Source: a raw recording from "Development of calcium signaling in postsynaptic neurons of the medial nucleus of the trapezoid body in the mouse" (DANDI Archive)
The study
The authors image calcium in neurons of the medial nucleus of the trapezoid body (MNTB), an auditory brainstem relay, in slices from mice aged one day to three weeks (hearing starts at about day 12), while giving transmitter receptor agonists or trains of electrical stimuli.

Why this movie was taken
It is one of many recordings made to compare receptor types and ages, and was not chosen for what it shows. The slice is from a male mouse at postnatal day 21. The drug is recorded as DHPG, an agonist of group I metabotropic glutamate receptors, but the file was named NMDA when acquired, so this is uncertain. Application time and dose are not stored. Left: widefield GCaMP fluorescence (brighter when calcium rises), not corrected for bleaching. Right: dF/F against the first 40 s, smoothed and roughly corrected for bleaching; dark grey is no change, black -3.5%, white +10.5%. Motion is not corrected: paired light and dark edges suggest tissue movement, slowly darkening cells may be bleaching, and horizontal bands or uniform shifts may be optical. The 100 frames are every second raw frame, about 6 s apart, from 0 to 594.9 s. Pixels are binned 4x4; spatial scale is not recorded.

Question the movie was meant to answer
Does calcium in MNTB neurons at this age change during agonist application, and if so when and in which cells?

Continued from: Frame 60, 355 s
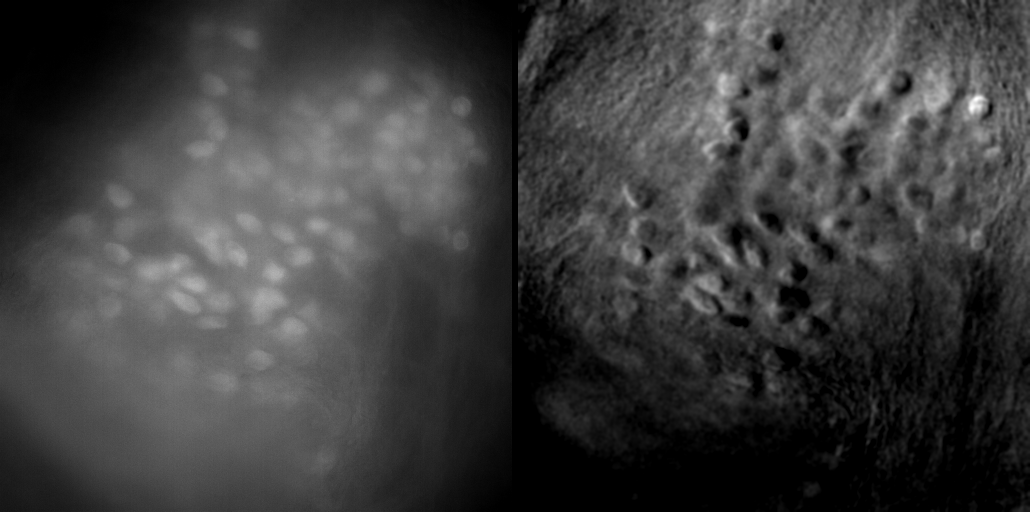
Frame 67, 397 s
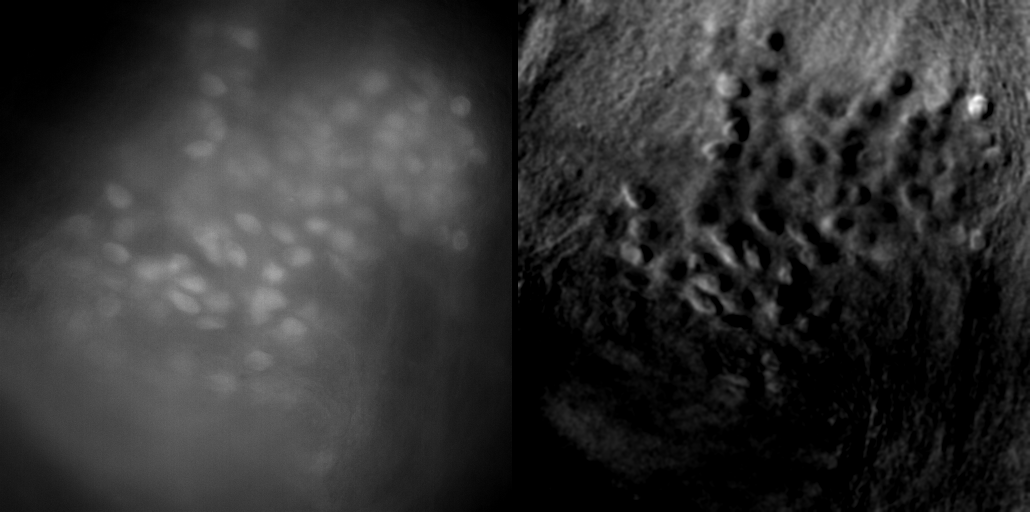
The MNTB neurons have mostly finished their visible calcium response, and no broad second wave follows. Through 373 s the cells change little. By 385 s, and more strongly by 397 s, many dense-group somata become dark, filled spots. The slice's creep has sped up to about three times its earlier rate, and the cell-poor tissue below the cluster darkens too. When each soma is followed as it moves, only a small loss relative to its surroundings remains, somewhat larger in earlier responders than in cells that never responded. Most of the darkening is therefore displacement and a shared optical or bleaching change, with a little residual calcium clearance in former responders.

One central soma gains a light patch that strengthens as its opposite side darkens. This is the leading edge of a displaced, recovered responder, whose own signal is still falling, so it is not a late calcium rise. The soma at the outer margin keeps its late-gained brightness, and the small edge cell and the upper cell of the central pair are also still partly raised. Recovery time therefore differs by minutes between neurons.

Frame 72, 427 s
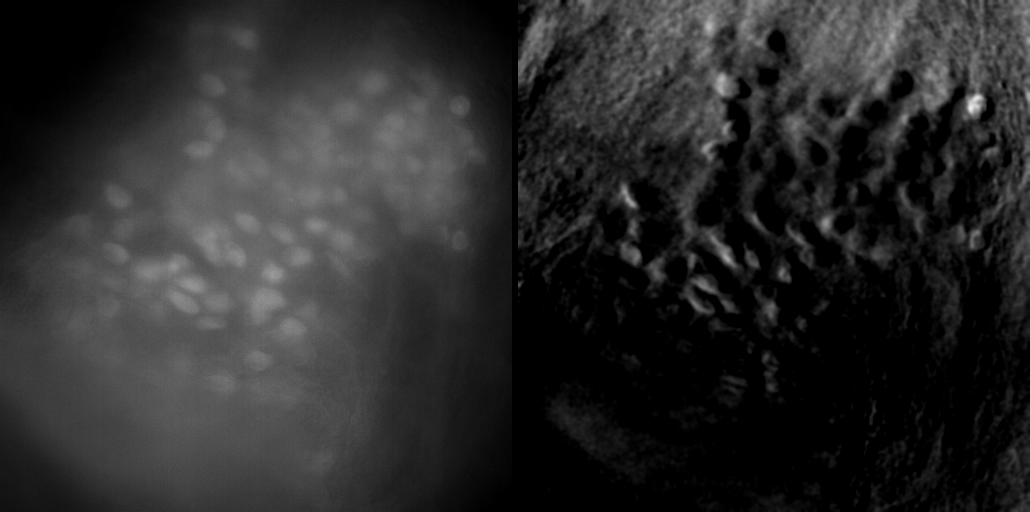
No MNTB neuron visibly joins a new calcium response during these 30 s, and the late state of the slice deepens. The dense-group somata darken further, mostly from about 415 s, until neighbouring dark spots begin to merge. Responders and neurons with no obvious earlier response sink together, and the tissue between them dims too. Bleaching of GCaMP-rich cells, slow defocus or optical drift therefore explains this better than a shared fall in calcium. Many somata are now at the display's dark limit, so any last calcium clearance in them could not be followed there. In the raw fluorescence they remain visible, with no sign that the cells are being lost.

The soma at the outer margin stays bright. Its dark flank widens as the slice creeps, but the cell remains about 2% above its surroundings when followed as it moves, so its late rise is being held rather than produced by displacement alone. The central soma's light patch strengthens with the creep without filling the cell, as expected of a displaced edge.

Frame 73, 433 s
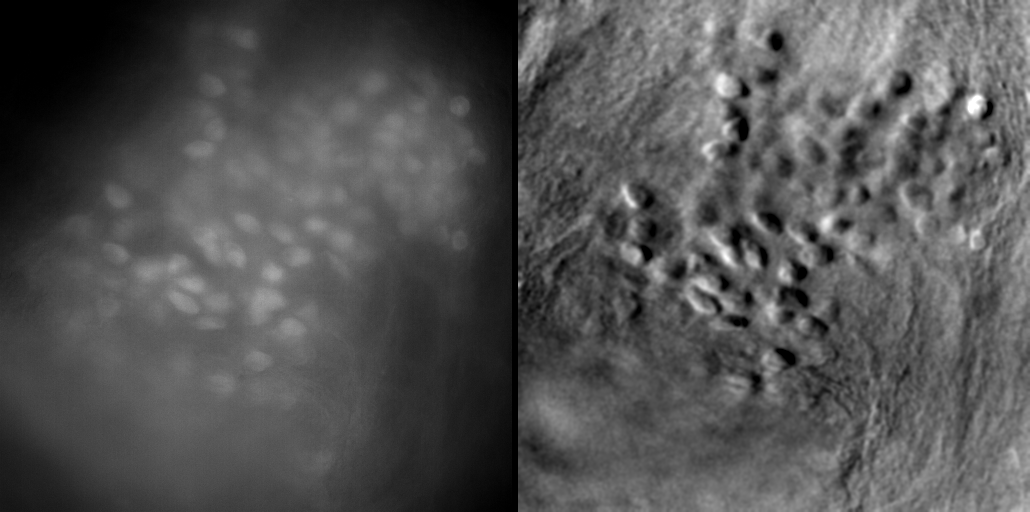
The MNTB neurons show no convincing new calcium response here; the sudden lightening is almost certainly optical. Within 6 s, the tissue below and beside the cluster returns from the display's dark limit to near baseline, and cell-poor fibre tracts rise along with the somata. A calcium wave should favour the GCaMP-rich neurons, but raw fluorescence steps up by about 4% in the cells and in the tissue around them alike, leaving the contrast between them unchanged.

The dense-group somata become separate grey spots again, so much of the deepening and merging I described at 427 s was an optical offset rather than bleaching or slow defocus. They remain somewhat darker than the tissue between them, leaving room for some of either.

Most central somata now show a light edge on one side and a dark edge on the opposite side, in a shared direction, so the slice has crept as a whole since baseline. The bright soma in the upper strand owes its light side to this creep and is back near its starting level. The soma at the outer margin also has a dark flank but remains raised when followed as it moves, so sustained calcium is more likely there.

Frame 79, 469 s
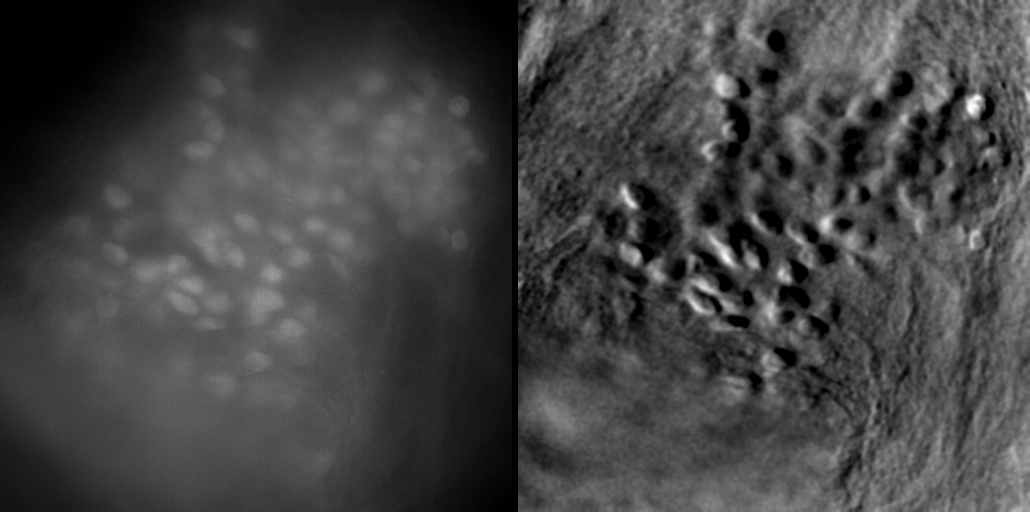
No MNTB neuron visibly starts a new calcium response over these 36 s; the slice stays in its late, post-response state. The dense-group somata and the tissue among them darken again, but in steps: they dim by 439 s, partly recover by 445-451 s, then sink to their darkest at 469 s. Calcium clearance would not be expected to reverse across so many cells together, so the steps are probably optical. The net darkening is stronger around the neurons than in the fibre tracts beside them, which leaves room for slow bleaching or defocus of GCaMP-rich cells as well.

Central somata keep their light and dark edges in the same direction, and the dark sides deepen, consistent with continuing creep. The upper-strand soma's light side follows this creep and needs no sustained calcium. The soma at the outer margin and the small edge cell stay above their surroundings even when their movement is followed, so some calcium elevation probably persists in these two cells minutes after most neurons have recovered. The central light patch strengthens with the creep, as expected of a displaced edge.

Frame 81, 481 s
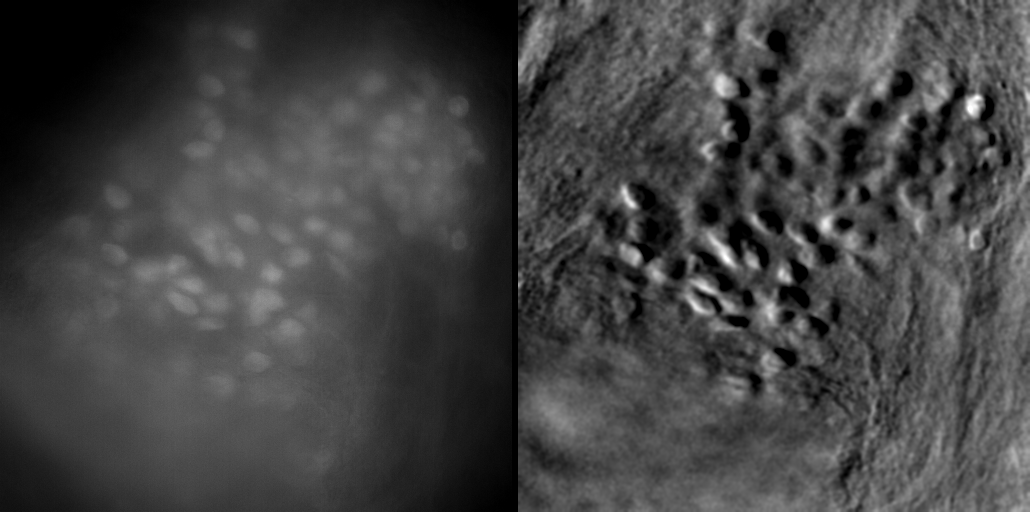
The MNTB neurons start no visible calcium response over these 12 s and stay in the same late state. Tissue above and below the cluster darkens at 475 s and has largely recovered by 481 s, in fibre tracts and cell-poor regions as well as around neurons, so this is optical banding again. A real, shared calcium fall and recovery should have been strongest in the GCaMP-rich somata, but these keep nearly the same pattern throughout.

The dense-group somata remain dark against the tissue between them after the band passes. This persistence supports a slower component beneath the optical steps, probably bleaching, defocus or slice creep, although clearance of residual calcium in former responders cannot be excluded. The bright somata at the outer margin and in the upper strand, and the central light patch, are also essentially unchanged, so they give no new evidence for sustained calcium over displacement.

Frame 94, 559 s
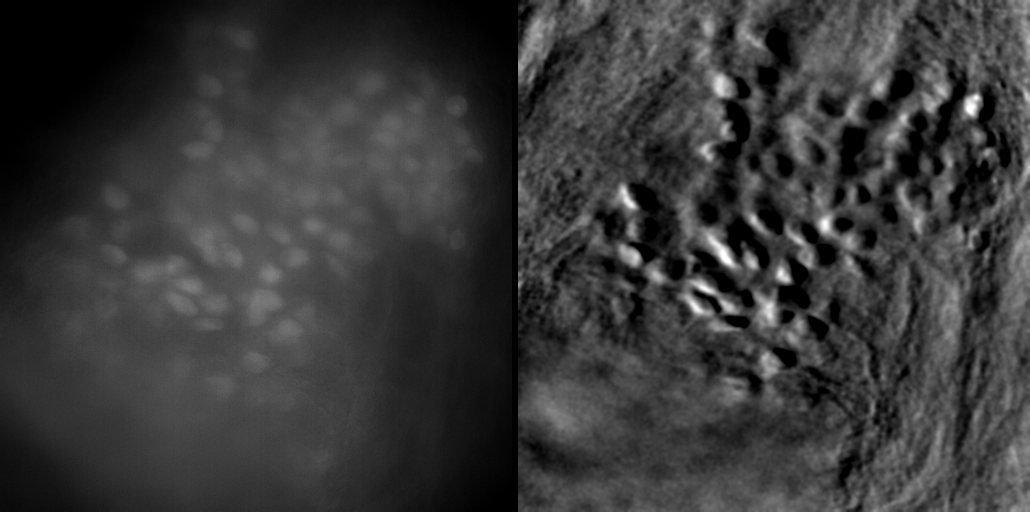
No MNTB neuron starts a convincing new calcium response over these 78 s, but one of the first responders now loses most of what was left of its signal. The small edge cell had held a reduced rise for more than five minutes; between about 490 and 540 s it falls to near its surroundings and ends as a faint, dark-edged outline. No other soma falls as much, and cells along the same margin do not fall with it, so calcium is probably finally clearing there as supply fails. A local loss of focus remains possible.

The outer-margin soma also declines, more slowly, as its dark flank broadens. Its late rise is probably subsiding while the cell moves off its baseline position.

Light and dark edges strengthen together across central, upper-strand and dense-group somata as the slice continues to creep at a steady pace. In raw fluorescence the cells sit farther toward their light sides, so displacement explains much of the growing contrast. The central light patch grows with it, adding no support for late calcium entry or release. Many dense-group interiors also darken, which leaves room for bleaching or defocus.

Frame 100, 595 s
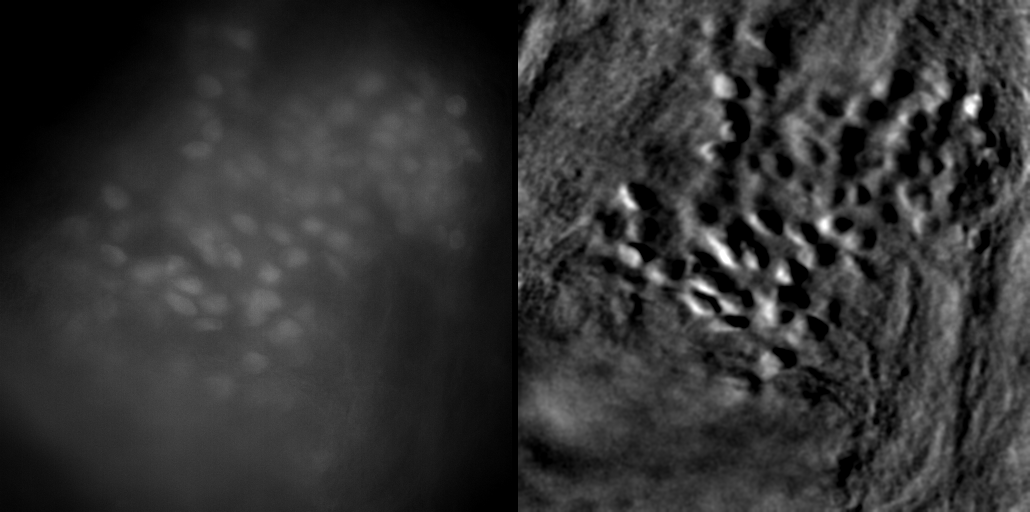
The MNTB neurons end the recording with no new visible calcium response. From 559 to 589 s the somata keep almost the same light and dark edges, yet the slice is still creeping at the pace of the previous minutes; each step is only a few hundredths of a cell width. By the end the cells have shifted by roughly a third of a soma diameter since baseline, enough to account for most of their paired edges. By 595 s the tissue below the cluster and around the dense group's outer margin darkens, in cell-poor regions as well as around neurons, which is probably optical banding again. The small edge cell sinks further with it, so that dimming does not show further calcium clearance. The outer-margin soma is still slightly above its surroundings, with a dark flank, so any remaining calcium rise is small.

Across the movie, the best evidence for agonist action remains the staggered filling of many, but not all, neurons from about 150 to 240 s, followed by uneven recovery. The somata remain distinct in raw fluorescence, with no sign of a lasting, population-wide calcium overload. Without a secure drug identity or application time, these cells cannot show whether store release or NMDA receptor entry drove the response.

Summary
MNTB principal neurons turn fast excitation from calyx of Held terminals into glycinergic inhibition. Other work suggests two routes for this drug to raise their calcium: group I mGluRs releasing it from IP3-sensitive stores, or NMDA receptors admitting it directly. Pumps, exchangers and buffers then restore rest.

The neurons showed no shared response until about 138 s. A small edge cell and several central somata filled from 150-156 s, and others joined by 180 s. Outer dense-group neurons filled at 192-210 s, and many inner ones from about 222 to 250 s. Recovery was uneven: the neuron ending the central row declined gradually after about 200 s, while the upper cell of the central pair kept rising to about 264-270 s and a far-side soma filled only from about 270 s. Most responses had faded by about 397 s, with no second wave. Two outer cells were exceptions: the small edge cell kept part of its rise until about 500-540 s, and a round marginal soma rose by itself between about 300 and 360 s, then slowly declined. Later dark spots and paired edges mostly reflect slice creep, about a third of a soma diameter in all, with optical banding and probably bleaching. Somata remained distinct in raw fluorescence to 595 s.

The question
The movie answers this largely. Calcium probably rises in many MNTB neurons, but not all, mainly between 150 and 240 s. With each soma followed through the drift and compared with its surroundings, about 40 of 63 clear somata rose by at least 1% in the response period, against 2 of 63 beforehand and none in the last minutes; the fraction depends on this threshold and on out-of-focus light. Filled somata show it at 156-180 s (edge and central cells), 198-210 s (outer dense group) and 222-250 s (inner dense group and scattered cells).

Other recordings from the same study help. A P14 slice given AMPA showed staggered filling in the same minutes, in roughly 40% of somata. Two other P21 DHPG slices showed few rises by the same measure (3 of 94 and 9 of 85 somata), although in one the tissue around the neurons brightened from about 144 s to 260 s. Agonist arrival near 2.4 min is therefore likely. The many responders here are unusual for DHPG at P21 among these few slices, so the file name NMDA deserves weight, but neither drug nor receptor can be settled.

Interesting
1. Neighbouring neurons responded tens of seconds apart, with dense-group recruitment running roughly from outer to inner. This could reflect drug access, receptor number or differing thresholds. Confidence is high for the stagger and moderate for its direction. Imaging with a co-perfused inert dye, repeated with reversed flow, would separate access from cell properties.

2. Response length differed greatly. The neuron ending the central row peaked near 200 s and lost most of its rise by about 270 s, while the small edge cell, among the first to respond, fell back only at about 500-540 s. Desensitisation, store depletion, firing or cell type could differ. Confidence is moderate for the durations and low for their cause. Full-rate imaging with cell-attached recording, with and without tetrodotoxin or store depletion, and post-hoc neuronal and glial staining would test this.

3. The marginal soma that brightened at 300-360 s did so while nearly all others recovered. Spontaneous firing, late store release or a local focus change could explain it. Confidence is moderate for the rise and low for its cause. Refocused or volumetric imaging, with a calcium-insensitive reference signal, would decide.

